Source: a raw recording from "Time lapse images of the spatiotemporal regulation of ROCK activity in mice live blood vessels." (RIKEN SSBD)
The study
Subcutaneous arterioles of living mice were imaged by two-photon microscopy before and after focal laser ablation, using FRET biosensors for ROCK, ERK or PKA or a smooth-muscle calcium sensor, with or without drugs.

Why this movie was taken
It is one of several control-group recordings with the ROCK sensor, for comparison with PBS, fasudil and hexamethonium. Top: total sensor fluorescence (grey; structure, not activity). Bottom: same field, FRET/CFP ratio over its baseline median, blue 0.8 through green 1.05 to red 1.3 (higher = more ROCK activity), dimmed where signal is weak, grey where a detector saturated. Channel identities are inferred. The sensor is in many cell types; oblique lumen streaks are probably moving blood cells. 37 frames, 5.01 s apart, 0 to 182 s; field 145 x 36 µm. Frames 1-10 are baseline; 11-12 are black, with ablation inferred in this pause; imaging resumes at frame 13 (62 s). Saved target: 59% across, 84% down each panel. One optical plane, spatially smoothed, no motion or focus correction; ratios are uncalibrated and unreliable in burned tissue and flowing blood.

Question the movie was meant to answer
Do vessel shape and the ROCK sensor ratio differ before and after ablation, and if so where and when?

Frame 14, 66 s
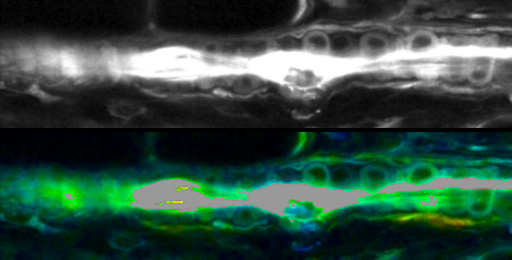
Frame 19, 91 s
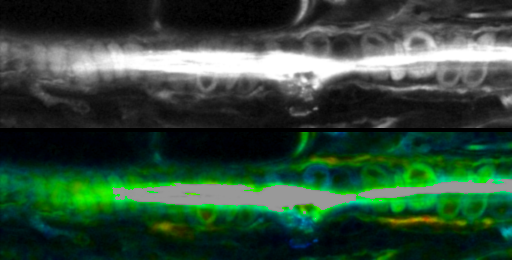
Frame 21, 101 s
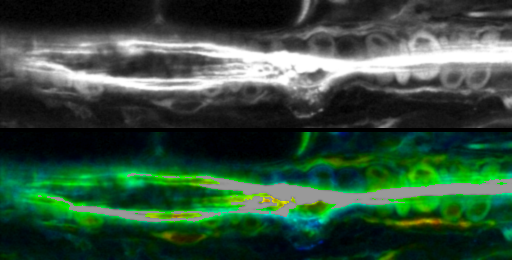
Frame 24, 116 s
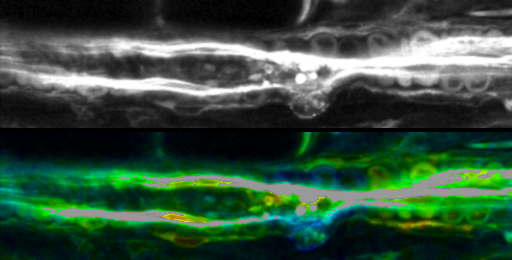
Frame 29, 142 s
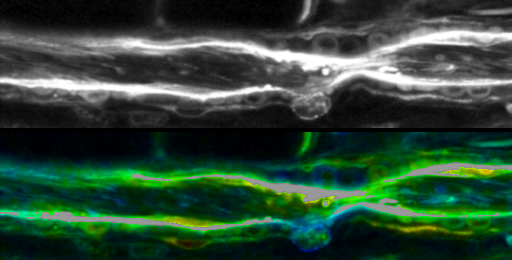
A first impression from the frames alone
A perivascular strand keeps a raised ROCK ratio while the vessel closes, reopens and closes again. Frames: the strand starts near reference, is raised by 66 s, peaks at about 81-91 s (noted 1.15-1.18) and stays raised to 182 s. It is dim and unsaturated, and its level does not follow lumen width. Inference: a fibroblast, pericyte-like cell or nerve-associated cell may sense injury (released ATP, stretch, thrombin) and hold ROCK on independently of muscle tone. It could also be a different cell brought into the plane by contraction, so cell identity is open.

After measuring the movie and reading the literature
A strand beside an injured vessel reports ROCK rise
After a laser burn, a thin strand just outside one mouse arteriole showed a higher ROCK-sensor ratio that built up over about 20 seconds and stayed high for two minutes, but it may not be the same cell as before the burn, nearby tissue rose too, and the long-lasting form was seen in only one recording.

Two tests that this claim needs are missing or went against it. The strand could not be shown to be the same one before and after the burn, and ROCK dependence could not be tested; the one fasudil movie speaks against it.

A subcutaneous arteriole was burned at one spot during a pause in imaging. When imaging resumed the vessel had clamped down, and a thin strand outside the lower wall, about 26-48 µm from the target, read higher on the ROCK sensor. Decoding the colour scale and following the strand gave 1.006 at baseline (SD 0.007), 1.086 in the first frame after the pause, a peak of 1.189 at 81 s, and 1.12-1.165 from 91 to 182 s. Spill from the saturated wall is unlikely, since tissue between mostly reads lower.

Four measurements limit this. The strand was also brighter during the climb and peak, as a plane change would give; only from 91 s is its estimated CFP near baseline. A brightness-profile match across the pause reaches only the 95th percentile of 85 unrelated strands, and is lower in 15 of 17 frames tested. Four reference regions gained about 4 points and one dim deep cell gained 10, against the strand's 14. The lumen reopened only partly, so independence of muscle tone is not shown. With one uncorrected plane and no images during the burn, a different cell moving into view could produce the result.

In the other movies, a strand rise beyond that of the field was found in 3 of 4 movies where one strand could be tracked. In control 200115_3b it rose from 0.961 to 1.054 and fell to about 0.945 while the field kept rising. This is the best evidence that strands can change apart from the field, but it is transient. In control 191212_6b the excess is marginal. In the fasudil movie the strand rose from 0.92 to 1.04-1.07 and stayed up. A sustained rise was thus seen in 1 of 3 untreated controls. Hexamethonium showed no perivascular rise but no lasting contraction either, and control 191229_1a changed plane.

I conclude that a burn-evoked ratio rise in some perivascular strands is slightly more likely than a plane change. Seen: the raised ratio. Untested: cell identity, ROCK as cause, and ATP, stretch or thrombin as trigger. The record does not report it; the source paper was not found. The nearest paper opened shows a ROCK sensor rising in cultured fibroblasts. Deciding tests are raw channels, z-stacks, a lineage marker and a phosphorylation-dead sensor.

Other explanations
1. Plane change, or a different cell with an already high ratio (about 35%).
For: the wall moved about 20 px in the pause; strand brightness is up in f13-17; at x 440-475 the strand is thicker and redder only in f14-17; the identity test fails to beat its null. Dim cell interiors, probably nuclei, read orange to red before ablation in some movies.
Against: the near segment climbs over six frames rather than in one step, though the plane may also drift. When the vessel partly reopens the baseline-like ring pattern returns, but the ratio stays near 1.15.

2. Field-wide rise from optics, detector, background, autofluorescence or normalisation (about 15% as main cause).
For: field +4-5 points, references +4, deep cell +10. Fields also rise in other contracted movies, fasudil included.
Against: the strand exceeds the four references by about 10 points; the 3b strand falls while its field rises.

3. Spill from the saturated wall, smoothing or dim-pixel bias (about 5%).
For: the wall is saturated and the display is smoothed.
Against: tissue between wall and strand mostly reads lower (1.04-1.06 at x 430, f29) than the strand (1.19).

Could the data handling have made it? One optical plane with no motion or focus correction can make it, by sampling another cell (rival 1). Smoothing and decoding from the 8-bit colour display can blur or shift values by some percent but are unlikely to give 14 points. There is no projection and no time averaging. The excerpt lacks frames 11-12, exactly where identity would be decided.

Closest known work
Nearest paper opened: PMC11548655 (passages). A ROCK FRET sensor in cultured NIH-3T3 fibroblasts rises with LPA and with ionomycin, through calmodulin/CaMKII; peak R/R0 change to LPA averages 2.7% (maximum 7.8%). Same: a ROCK reporter rising in fibroblasts within minutes. Different: culture, another single-colour sensor, drugs, a dead-sensor control, no vessel and no injury. Left as new: only the possible in vivo rise in a strand beside a burned arteriole, cell type unknown.
PMC13738708 (preprint; opened, abstract-length text only): laser injury starts an endothelial calcium wave reaching 197 µm, needing extracellular ATP beyond the first ring. Same: injury signal spreading over this distance. Different: endothelium and calcium, not perivascular cells or ROCK.
PMC4188025 (not opened; abstract seen): two-photon FRET calcium imaging in smooth muscle of mouse ear arterioles. Different: smooth muscle calcium, no ablation.
PMC10704358 (not opened; abstract seen): review of brain perivascular fibroblasts, whose physiological roles remain largely unknown.

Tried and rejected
First automatic ridge tracker: rejected for the middle segment in f14-16 because it jumped to the saturated wall; replaced by a guided tracker.
First 3b track: baseline sat on the wall; repeated with a corrected start.
Same-strand identity by intensity profile: tested, came out against or undecided. The first null returned NaN and was repaired. With the wider shift allowed in a check the match to baseline was 0.56-0.92, but several best shifts lay near the allowed limit of 15 px, so it was not used.
Drug test: one fasudil movie with a long pause and one hexamethonium movie without lasting contraction cannot decide ROCK dependence; as far as it goes, fasudil speaks against it.
Tone independence: the lumen proxy covers too narrow a range.
Regional band statistics mix structures and were used only as context.
Searches for the source paper and for in vivo injury-evoked ROCK in perivascular cells gave no direct match.

